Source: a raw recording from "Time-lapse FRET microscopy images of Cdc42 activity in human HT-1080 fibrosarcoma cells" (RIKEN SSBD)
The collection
HT-1080 cells expressing one FRET biosensor each, Raichu-Cdc42 (11 recordings) or Raichu-Rac1 (8), were replated on collagen-coated glass for about 1 hour and filmed during spontaneous random migration, to relate local GTPase activity to edge protrusion and retraction.
This movie: one of the Raichu-Cdc42 recordings, not selected for any event. Live cell in 10% serum, with no stimulus or drug recorded; widefield, 60x oil. Both panels show the same field at the same time. Left, grey: CFP + FRET (YFP) emission, the amount of membrane-targeted sensor, not activity. Right: FRET/CFP ratio, reporting Cdc42 activity, blue (1.42) through green and yellow to red (1.76); brightness follows sensor intensity and very dim areas are black. The colour range is fixed within this movie only. 0.329 µm per pixel, each panel 110 µm wide. 121 frames; the interval is uncertain (archive 10 min; about 1 min inferred as more likely), so count frames. Background subtracted and channels smoothed; no bleaching correction, so slow whole-cell colour drift may be technical. Fine speckle is noise; ratios at dim edges or on debris are unreliable.

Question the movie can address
How, if at all, does local Cdc42 activity relate to movement of the cell edge?

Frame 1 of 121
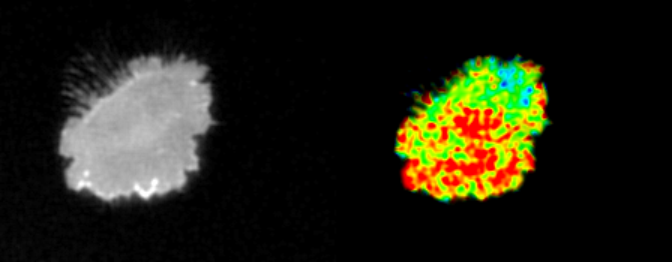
This is a single HT-1080 fibrosarcoma cell, spread on collagen and migrating without an imposed direction. In such cells, Cdc42 switches on when GEFs load it with GTP and off when GAPs promote GTP hydrolysis. Active Cdc42 can drive actin assembly through N-WASP-Arp2/3 and formins, and through PAK and MRCK it also influences adhesion and myosin contractility, so it could plausibly accompany either protrusion or retraction. Raichu-Cdc42 folds into a high-FRET state when its Cdc42 is GTP-loaded, so the ratio reports the local GEF/GAP balance. The experiment asks whether that balance tracks edge movement.

The cell is about 50 µm across, with a lobed margin and no single narrow tail. One flank carries a dense fringe of fine, roughly parallel processes beyond a smooth edge. These are probably retraction fibres left as that edge withdrew, although filopodia are possible. Along the opposite margin, sensor-rich folds suggest ruffled or piled-up membrane. Cdc42 activity is already uneven: high through the cell centre and the folded side, lowest in the broad lobe beside the fringe, though that lobe's outer rim has some higher patches. This hints at polarity, with the folded side as a possible front, but one frame cannot show which edges are moving.

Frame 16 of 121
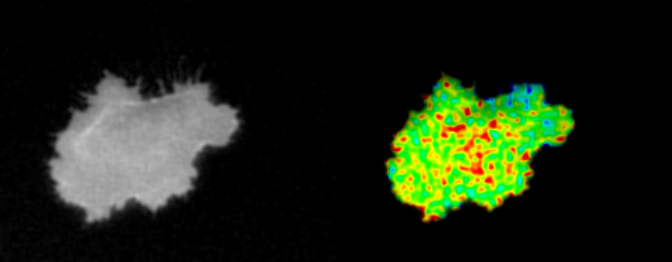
The cell is now protruding in several directions rather than along one axis. The low-Cdc42 lobe extends by roughly 9 µm, leaving a concavity behind it, while one end of the formerly folded margin advances by a similar distance over a broader stretch. A sheet overgrows part of the fringed flank, mainly from frame 11 on, and a sensor-rich ridge inside it marks about where the old edge lay. Near the lobe, an earlier thin sheet gave way to fibres by frame 9, which supports reading them as retraction fibres.

Cdc42 activity does not simply predict these advances. The lobe stays below the rest of the cell as it grows, apart from intermittent high patches at its tip, whereas the new sheet has intermediate activity and the advancing end of the folded margin keeps high rim patches. Arp2/3 driven by Rac1 may sustain the lobe, though Rac1 is not measured here. Much of the folded side's early fall comes in a single cell-wide step at frame 2, which may be technical; its advantage over the rest of the cell then fades gradually and is gone by about frame 10. My suggestion of a front on the folded side was too simple, since only one end of it advances.

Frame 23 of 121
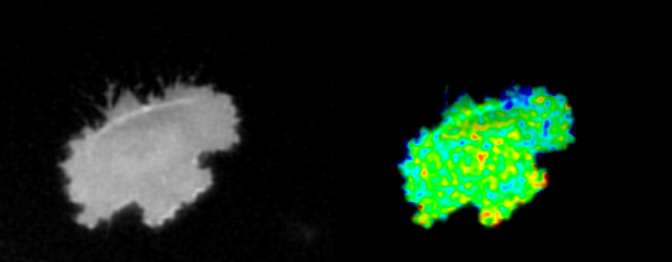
The cell is now trading one protrusion for others. The sheet that grew over the fringed flank shrinks from frame 17 and has largely collapsed by frame 21, leaving branched fibres, so the margin falls back toward the sensor-rich ridge. The adjoining end withdraws by roughly 4-5 µm. The lobe mostly widens, rounding off and spreading over neighbouring fibres, while the formerly folded side pushes out blunt lobes on either side of its concavities: about 5-6 µm on the side nearer the broad lobe and about 3 µm at the far end.

Cdc42 now matches movement better on that side. Activity rises at the rims of its lobes, clearest in frames 18-19, and later at the bump facing the broad lobe as it advances; the lobe at the far end stalls after frame 19 as its rim activity eases. Local GEF recruitment probably supports these advances, but the order of cause and effect is unresolved. Activity in the collapsing sheet falls below the cell average as it starts to shrink, although its thin margin makes the ratio uncertain. The broad lobe still spreads with low Cdc42, so high activity is not a general requirement. The cell-wide fall at frame 17 partly reverses by frame 18, so it is weak evidence for regulation.

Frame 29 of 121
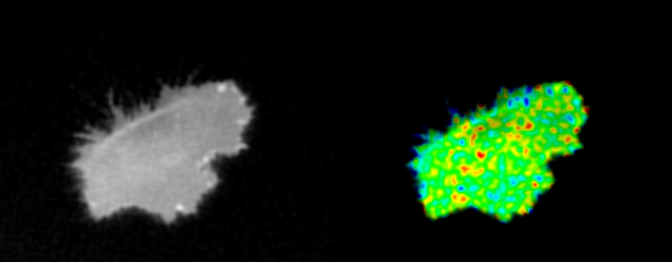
The cell is starting to polarise: the broad lobe advances by about 4-5 µm while the opposite end pulls in by a similar distance. That withdrawal is mostly late, in frames 27-29, and leaves fresh spiky fibres around the end, presumably retraction fibres still held at collagen adhesions as the body contracts. From frame 27 the lobe's rim gathers sensor-rich patches, probably ruffling membrane.

Cdc42 activity in the lobe rises toward that of the body by frame 25 and is again close to it at frame 29, despite a dip at frame 28, so its earlier low state is not fixed. Cell-wide flicker is of similar size, so only this narrowed contrast counts. The two blunt lobes on the formerly folded side show rim activity peaking at frame 24, yet they no longer advance; they then narrow and shorten by about 2 µm as it fades. High Cdc42 there outlasts protrusion, perhaps sustaining ruffles or adhesion rather than edge advance.

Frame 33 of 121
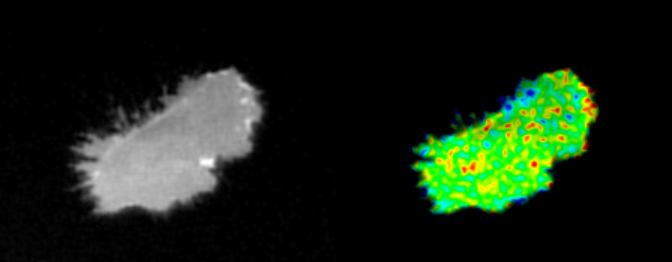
The cell's front-rear axis is consolidating. The broad lobe advances by another 3-4 µm, while the body margin at the opposite end retreats by about 2-3 µm over most of its width and nearly 6 µm at the corner beside the fringed flank, leaving long spiky fibres that fit retraction fibres still attached to collagen. The blunt lobes on the formerly folded side keep shrinking, and the fringed flank has drawn back almost to its old ridge. Actomyosin contraction probably empties the rear and sides as actin assembly extends the lobe.

Cdc42 activity is still patchy at the front. The lobe interior dips at frame 31 and recovers, within the flicker seen before, but high patches at its outer rim become more extensive by frame 33, alongside ruffle-like sensor-rich folds. This suggests GEF activity is concentrating at the advancing rim, although ruffles moving between exposures could distort the ratio. The lobe's thin side next to the fringe stays low. The retreating end shows no lasting Cdc42 rise, so its withdrawal does not appear to need one. A bright sensor-rich clump in the concavity behind the lobe is probably folded membrane, without matching high activity.

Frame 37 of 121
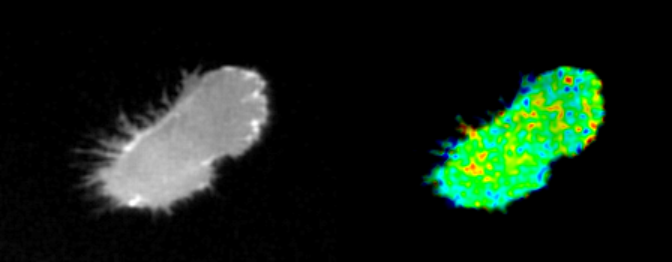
The cell is contracting into a smoother, elongated body. The rear margin withdraws by about 4-5 µm and rounds off, leaving fibres anchored beyond it, while the leading lobe gains about 3-5 µm, most at its tip. The blunt lobes on the formerly folded side have merged into a continuous convex edge. Beside the leading lobe, the thin low-Cdc42 margin gives way to spikes, probably retraction fibres. Cortical tension and actomyosin contraction could explain the rounding, with sensor-rich patches along the rear and fringed flank fitting membrane gathering as the spread area shrinks by about 7%.

A low-Cdc42 band develops around the rear from frame 35, narrows at frame 36 and is broad again at frame 37, while the interior just ahead of it keeps high patches. GAPs may outpace GEFs where the edge withdraws, though thinning margins could bias the ratio. At the front, rim activity drops at frame 34 and then returns only partly, in patches along the lobe's outer side, by frames 36-37, although the lobe keeps advancing and ruffle-like folds persist. The concentration of rim activity I suggested at frame 33 was therefore not sustained.

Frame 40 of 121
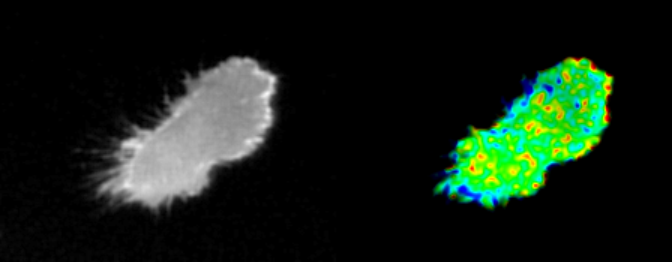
The cell is now moving forward along its established axis. The leading lobe advances steadily by about 4 µm, and its smooth margin becomes angular and scalloped. The rear end creeps in by no more than 2-3 µm through frame 39, then parts of it, including the corner next to the fringed flank, pull in by about 4-6 µm in the single step to frame 40, leaving a sensor-rich ridge with fibres beyond it. Such a step fits contraction building tension until some collagen adhesions yield, though neither force nor adhesions are imaged.

Cdc42 activity rises again at the lobe's rim from frame 38 and forms a broken, narrow band around its tip and outer side by frame 40, while the interior just behind stays moderate. Cdc42 may be helping Arp2/3 or formins build actin at this edge, but the rim advanced at frame 37 with less activity, so the coupling is loose. The rear and fringed margins stay low. A slight offset between channels could exaggerate this front-high, rear-low contrast.

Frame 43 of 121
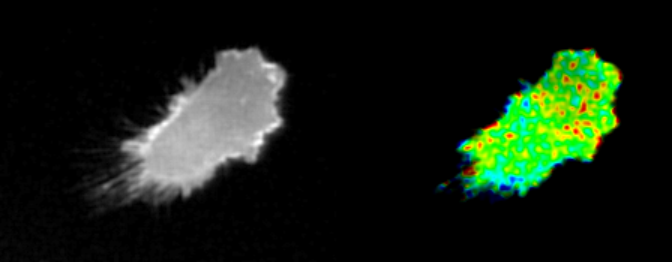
The cell keeps translocating along its established axis, with the rear body now pulling in further than the front gains. The leading lobe advances by about 3-4 µm at its tip and outer side, where its margin breaks into blunt, angular points with sensor-rich folds, so assembly there is probably uneven. The thick rear body withdraws by about 5-8 µm over several frames, most at its underside corner, and the membrane between its long fibres thins. These fibres line up with the direction of travel, as expected for retraction fibres still anchored to collagen. A small bump behind the lobe with high Cdc42 at frame 41 is smoothed away by frame 43.

Cdc42 activity now gathers in patches inside the front half from frame 41, while the rim band of frame 40 breaks up into spots at the corners and the tip still advances. High activity therefore marks the front region more than the moving edge. The rear underside remains low, but high streaks appear along the withdrawing fringed flank and among rear fibres; in such thin, shifting membrane they may be ratio errors.

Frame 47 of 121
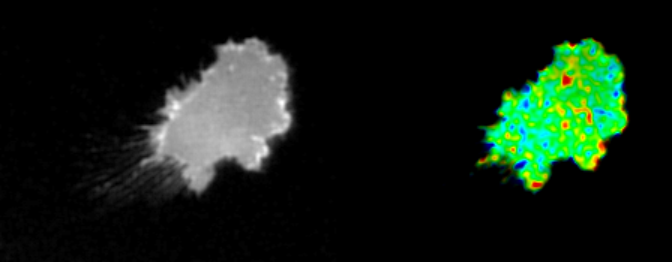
The cell is shortening and widening: its rear corner pulls forward by about 8-10 µm while the front tip gains only about 3 µm. Long retraction fibres are left on the collagen. Membrane gathers in a sensor-rich ridge at this corner in frames 44-45, then disperses as withdrawal continues, fitting contraction that first bunches the rear surface.

Two sites now turn active away from the front tip. Across the concavity from the rear underside, a ruffled lobe starts to push out by about 3 µm from frame 45, and its rim carries high Cdc42 from the same frame. The rear underside also changes behaviour: a blunt lobe fills in among its fibres at frame 46 and is broader at frame 47, although its tip gains little ground. Cdc42 activity there switches from low at frame 45 to high at the lobe's tip in both later frames, so local GEF activity may be restarting actin assembly within this withdrawing region. Activity and lobe appear together, leaving cause and effect unresolved, and the thin margin calls for caution. Meanwhile, the front interior's high patches thin out as the tip advances, again showing loose coupling; part of this drop is cell-wide and may be technical.

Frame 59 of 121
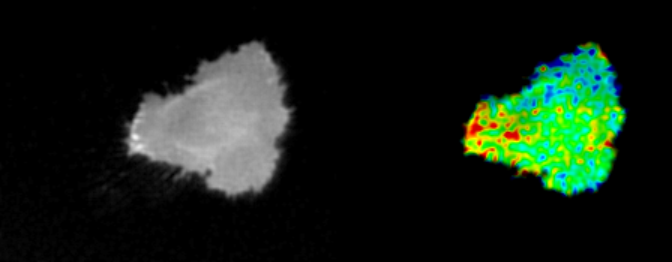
The cell is losing its single axis: the old front gives way while a side lobe and then the former rear corner protrude, so the front is moving to new sites. The ruffled lobe across the concavity from the rear underside spreads by about 9 µm, mostly by frame 53. Its rim has high Cdc42 during that growth, then fades as it slows. The old front creeps forward until about frame 51, then draws back by 3-4 µm at its tip. Its Cdc42 falls below the cell average at frame 49, shortly before it starts to withdraw, so loss of activation may help end this protrusion.

After frame 53 the rear corner reverses, pushing a sheet out by about 8 µm, beyond a curved ridge that probably marks the thicker cell body. Cdc42 rises across this sheet and deep behind its edge, strongest at frame 59. Rising in one region as the front stays low, this is unlikely to be technical drift. GEFs may be sustaining actin assembly here, but activity and advance build together, leaving causality open. The rear-underside lobe withdraws, so the restart suggested at frame 47 did not last.

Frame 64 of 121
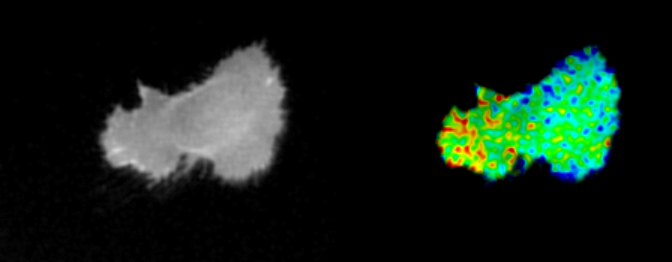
The cell has reversed its polarity: the former rear corner is now the leading lobe, advancing at about 1.5 µm per frame (7-8 µm in all). From frame 61 it also widens sideways over the underside fibres, suggesting that actin assembly and fresh adhesion are expanding the protrusion. Its fringed-flank side extends a pointed corner by about 4 µm in frames 63-64. Meanwhile, the side lobe across the concavity withdraws by about 5 µm, and the old front draws in by up to about 4-5 µm along its fringed-flank side while its outer side barely moves. The cell narrows between the two ends, presumably under tension.

High Cdc42 travels with the new lobe, while the body behind it has lower activity, so this is a sustained front zone rather than a brief burst. Within it, patches reshuffle every frame, and the sideways-growing margin has only moderate activity. Cdc42 therefore matches the protruding region better than each edge point. Low-ratio margins on the withdrawing side lobe and fringed flank fit reduced activation, though they are thin. Sensor-rich folds at the tip mostly fade by frame 64 as advance continues, so the high ratio is not simply thick membrane.

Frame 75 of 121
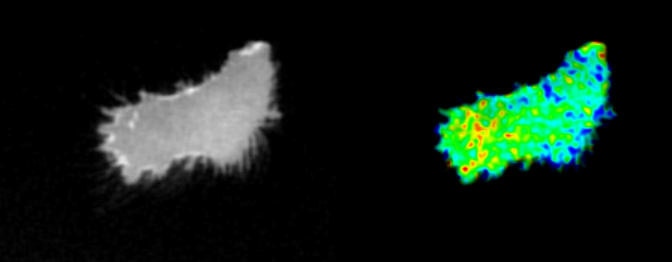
The cell's reversed front stalls, and the cell contracts into a narrower band with competing ends. The leading lobe gains about 3 µm by frame 68, then its margin falls back between spikes, more likely anchored retraction fibres than new filopodia. Its lower corner still pushes outward by about 5 µm over the underside fibres. The side lobe shrinks to a point by frame 71 and is largely withdrawn by frame 75, leaving parallel fibres. The old front's outer flank also withdraws, consistent with actomyosin contraction, though myosin is not imaged.

Cdc42 eases in the outer part of the leading lobe from frame 64 and reaches the cell average by about frame 71, so its activity declines as its advance slows and stops. By frame 75 the strongest patches lie mainly behind its spiky edge, apart from a hot spot near the growing corner. The old front's tip shows the opposite: a high rim by frame 73 joins a sensor-rich fold at frame 75, as the tip broadens and regains about 2-3 µm. GEF activity may be returning there. The side lobe's tip turns high briefly at frames 70-71, when most of its withdrawal is already done, and this does not restore protrusion.

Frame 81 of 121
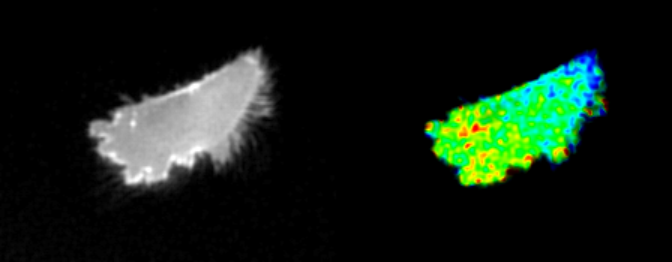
The cell regains the axis set at frame 64: its spiky leading lobe protrudes again as the old front collapses. From frame 79 the spikes give way to blunt lobes, the outermost advancing by 3-4 µm overall, and the lower corner widens along the underside in frames 80-81 with sensor-rich, probably ruffled rims. Actin-driven membrane may be refilling the gaps between anchored fibres. The old front narrows to a point by frame 78, then withdraws by about 4 µm. Its outer flank draws in more gradually, leaving long fibres consistent with contraction against collagen adhesions.

Cdc42 strengthens in the lower corner at frames 80-81 as it widens, while the old front's side stays low, so cell-wide flicker does not explain it. A comparable brightening of the leading lobe at frame 77, without much growth, came with a rise across the whole cell, so it says little about whether activity is sufficient. The old front's hot rim fades after frame 77, around when its tip stops advancing, and is low by frame 81; the GEF return I suggested at frame 75 did not last.

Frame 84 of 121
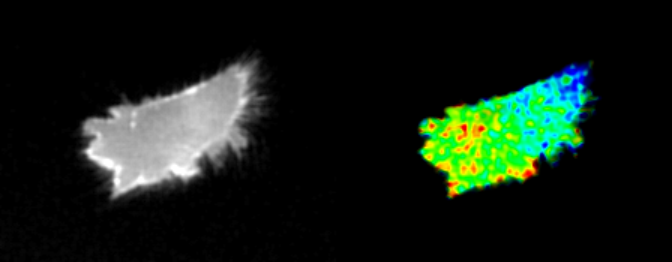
The cell keeps moving along its restored axis, with the front now growing mainly from its lower corner. That corner extends by about 6 µm, mostly in frames 83-84, and sharpens into a point, while the outermost lobes gain 2-3 µm. The underside bump behind it pushes out by about 4 µm and the notches between them fill in, probably as actin-driven membrane spreads between anchored fibres. The old front draws in by about 5 µm, leaving longer fibres and small webs of membrane between them, consistent with a contracting rear still held to collagen.

Cdc42 is polarised along this axis: the front half stays high as the low zone persists in the withdrawing end. High activity strengthens at the rims of both the bump and the lower corner by frame 82, before most of their outward movement, and persists as they advance. These rims are sensor-rich, so the ratio is more trustworthy there than in the fibres. This fits Cdc42 supporting protrusion locally, but some of the strongest interior patches lie well behind the edge, so the front zone remains the better match.

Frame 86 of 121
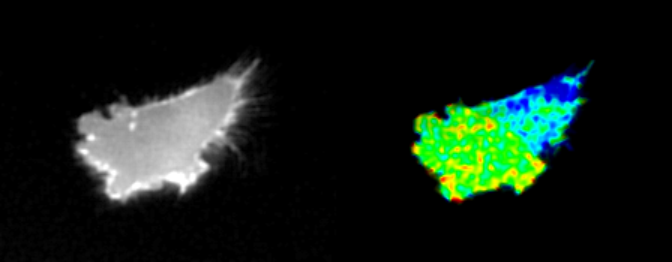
The cell is drawing its rear into a tapering tail while the front keeps spreading toward the underside. Most of the web beside the underside bump collapses by frame 85, and the adjacent rear margin retreats by about 3-5 µm, leaving long fibres and one thicker strand at the tail tip. This fits contraction narrowing a rear still held by adhesions. Meanwhile, the bump pushes out a point by about 5 µm, nearly all by frame 85, and the lower corner stops lengthening and broadens into a blunt lobe. Growth has therefore shifted along the front edge.

Cdc42 follows the bump fairly well: its rim is high before and during the rapid advance, then eases at frame 86 as growth slows, although the front interior also dims then. The boundary with the rear sharpens, with high and low activity only a few micrometres apart beside the bump, suggesting locally different GEF/GAP balances. The lowest zone, along the tail's fringed flank, includes thin membrane, so its depth is less certain.

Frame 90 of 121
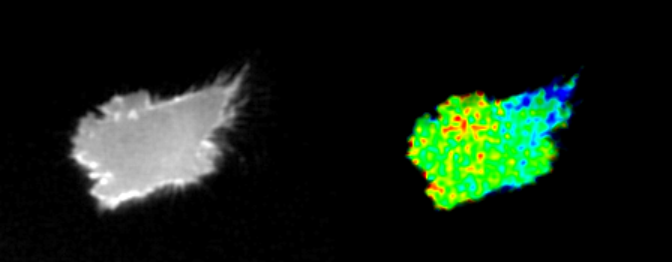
The cell is opening a second growth zone where its front meets the fringed flank. From frame 88 a ruffled sheet spreads out there by about 4 µm, mostly in frames 89-90, past a sensor-rich ridge, while the lower corner gains 4-5 µm. The underside bump's point thins to a stub and is gone by frame 90, yet the bump itself fills toward the tail by about 3 µm. The tail tip shortens by around 3 µm and narrows among its fibres, probably under continued contraction.

Cdc42 matches growth at the front. The lower corner keeps one of the most active rims as it advances, and patches strengthen at and behind the new sheet as it emerges, its base holding some of the strongest activity by frame 90, fitting local GEF activity. Over the same frames the bump falls to intermediate activity with a low underside rim, yet it still spreads. Opposite changes in one cell argue against flicker and show that rising Cdc42 is not needed for every advance. The sharp front-rear boundary noted at frame 86 has blurred into a gradient, although the tail itself stays low.

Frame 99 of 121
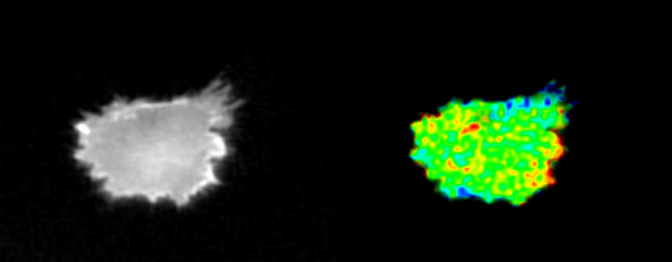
The cell is losing its front-rear axis again, becoming more compact as growth shifts to the underside. The sheet on the fringed flank breaks into spikes by frames 95-96, the outer front slips back by about 2 µm, and the lower corner draws in by about 4-5 µm and rounds off by frame 99. The tail briefly fills out into a blunt end at frame 93, then shortens into a cluster of fibres, consistent with contraction against collagen adhesions. Meanwhile, the underside margin beside the bump bows outward by about 5-6 µm, mostly from frame 95, and the bump grows blunt, ruffled lobes.

Cdc42 activity relocates with this growth. The bump's lower corner brightens modestly by frame 95, then its lobes carry strong, sensor-rich rims at frames 98-99. The old lower corner loses its high rim gradually and is at or below the cell average by frame 95, just before its main withdrawal, and is low by frame 99. These orders suggest that local GEF activity may help prepare protrusion and that its loss may permit retraction, although causality remains open. The link is still loose: the tail's brief refilling occurs at low Cdc42, and the old front keeps some hot patches without advancing.

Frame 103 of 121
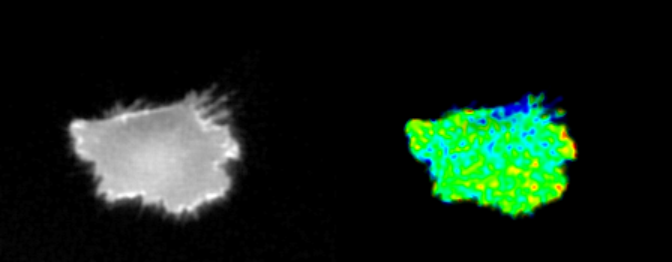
The cell is building a new front across its underside while the opposite flank contracts. The bump's lobes advance by about 4-5 µm, and the neighbouring underside margin gains about 3-4 µm. The fringed flank pulls in by about 2-3 µm and straightens, as if under tension. Membrane at the tail's base thins behind a sensor-rich ridge by frame 101, leaving separate fibres by frame 103. The outer front caves in below its upper corner, which gains little ground and may stand out mainly because the edges around it withdraw.

Cdc42 activity broadly follows this new axis: low activity spreads along the fringed flank, while the underside half stays higher despite a cell-wide drop at frames 102-103. The bump's outer lobe keeps an active rim as it advances. The underside rim is still near the cell average at frame 100 as the margin starts to move, becomes high at frames 101-102, and eases at frame 103 while still spreading; the bump's lower corner dims after a peak at frame 101. The old lower corner's rim also recovers from low to high by frame 102 as that corner begins to edge outward again. Activity therefore rises with growth here rather than clearly ahead of it, though the global drop weakens the timing of the fall.

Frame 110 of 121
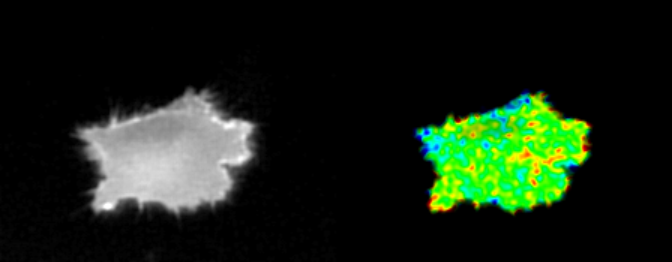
The cell is stretching between two separate protrusions: its underside front is giving way to the bump's outer lobe and the old leading lobe's lower corner. The bump's lobe extends by about 4-5 µm at its tip and up to 7 µm on the side toward the tail, and the notch below it deepens; the lower corner gains about 4 µm, mostly by frame 108. Between them the underside margin forms a point, then blunts without lasting gain. The upper corner withdraws by about 3 µm into spikes, consistent with continued contraction. The tail's fibres shorten as membrane fills between their bases beyond a sensor-rich ridge.

Cdc42 activity matches both protrusions fairly well. The bump keeps a patchy active rim. The lower corner's rim is high by frames 104-105, early in this stretch of growth although the corner was already moving. It dips with the cell at frame 107, then stays high as growth slows, perhaps supporting the ruffle-like, sensor-rich tip. The withdrawing upper corner turns low, although it is thin. Coupling remains loose: the tail's web starts to spread at low activity and only reaches about the cell average by frame 110, while hot patches under the fringed flank bring no comparable advance, though sensor there is dim.

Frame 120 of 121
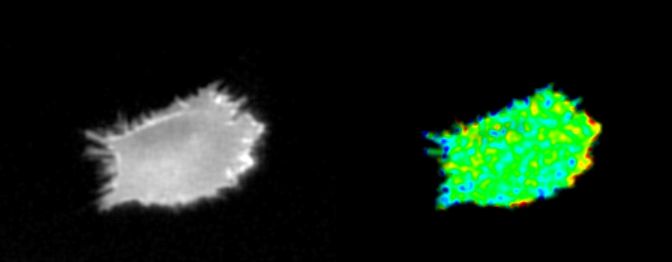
The cell is reversing its axis again: the bump's side becomes a broad front while the old leading end becomes a rear. Membrane largely fills the notch below the bump's lobe by frame 115, and from about frame 115 spreads by up to 7 µm between that lobe and the tail, turning separate protrusions into one convex edge, with the lobe tip itself gaining about 4 µm. The opposite end's upper corner refills by about 4 µm over frames 113-116, then collapses into fibres as the margin behind it retreats by roughly 5 µm, probably through actomyosin contraction.

Cdc42 activity shifts at the rims. The upper corner's brief refilling comes with a rise from low to above the cell average at frames 113-114, and activity falls again before the collapse. The lower corner stays high through frame 113 but is low by frames 116-117 as its ruffle disappears and it draws in. Patches along the new front become a broken high band by frame 120, though much of the notch had already filled and a low zone lay behind this edge at frame 117. Local GEF activity may therefore reinforce an established front, loosely coupled to advance. The interior's fall by frame 112 is cell-wide and not counted.

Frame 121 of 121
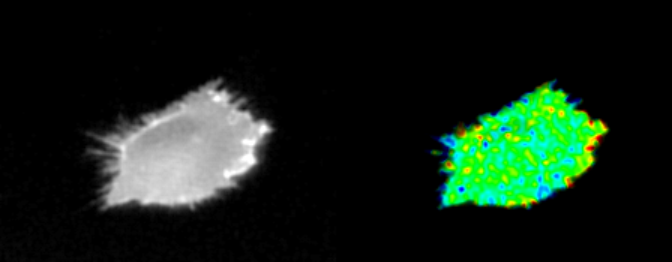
The cell ends the movie still moving along its newly reversed axis. The rear's upper corner pulls in by about 4-5 µm in this single frame, while its fibre tips stay nearly fixed and long fibres become exposed between them. This is good evidence that they are retraction fibres anchored to collagen, with the body probably drawn forward by actomyosin contraction. The bump's lobe gains about 2 µm at its tip, and the membrane below it gathers into thicker, ruffle-like folds with little net advance.

High Cdc42 persists in a broken band along this front, still fitting GEF activity that reinforces an established front. The hot patch on the underside margin shrinks without clear edge movement, and the spots among the dim rear fibres are unreliable. Across the recording, local Cdc42 activity follows edge movement in a graded way: advancing margins are usually above the cell average and withdrawing ones below it. The match is moderate, and it is best when activity is compared with movement at the same moment or one frame earlier, so a rise in Cdc42 neither consistently precedes protrusion nor guarantees it. These correlations cannot establish cause.

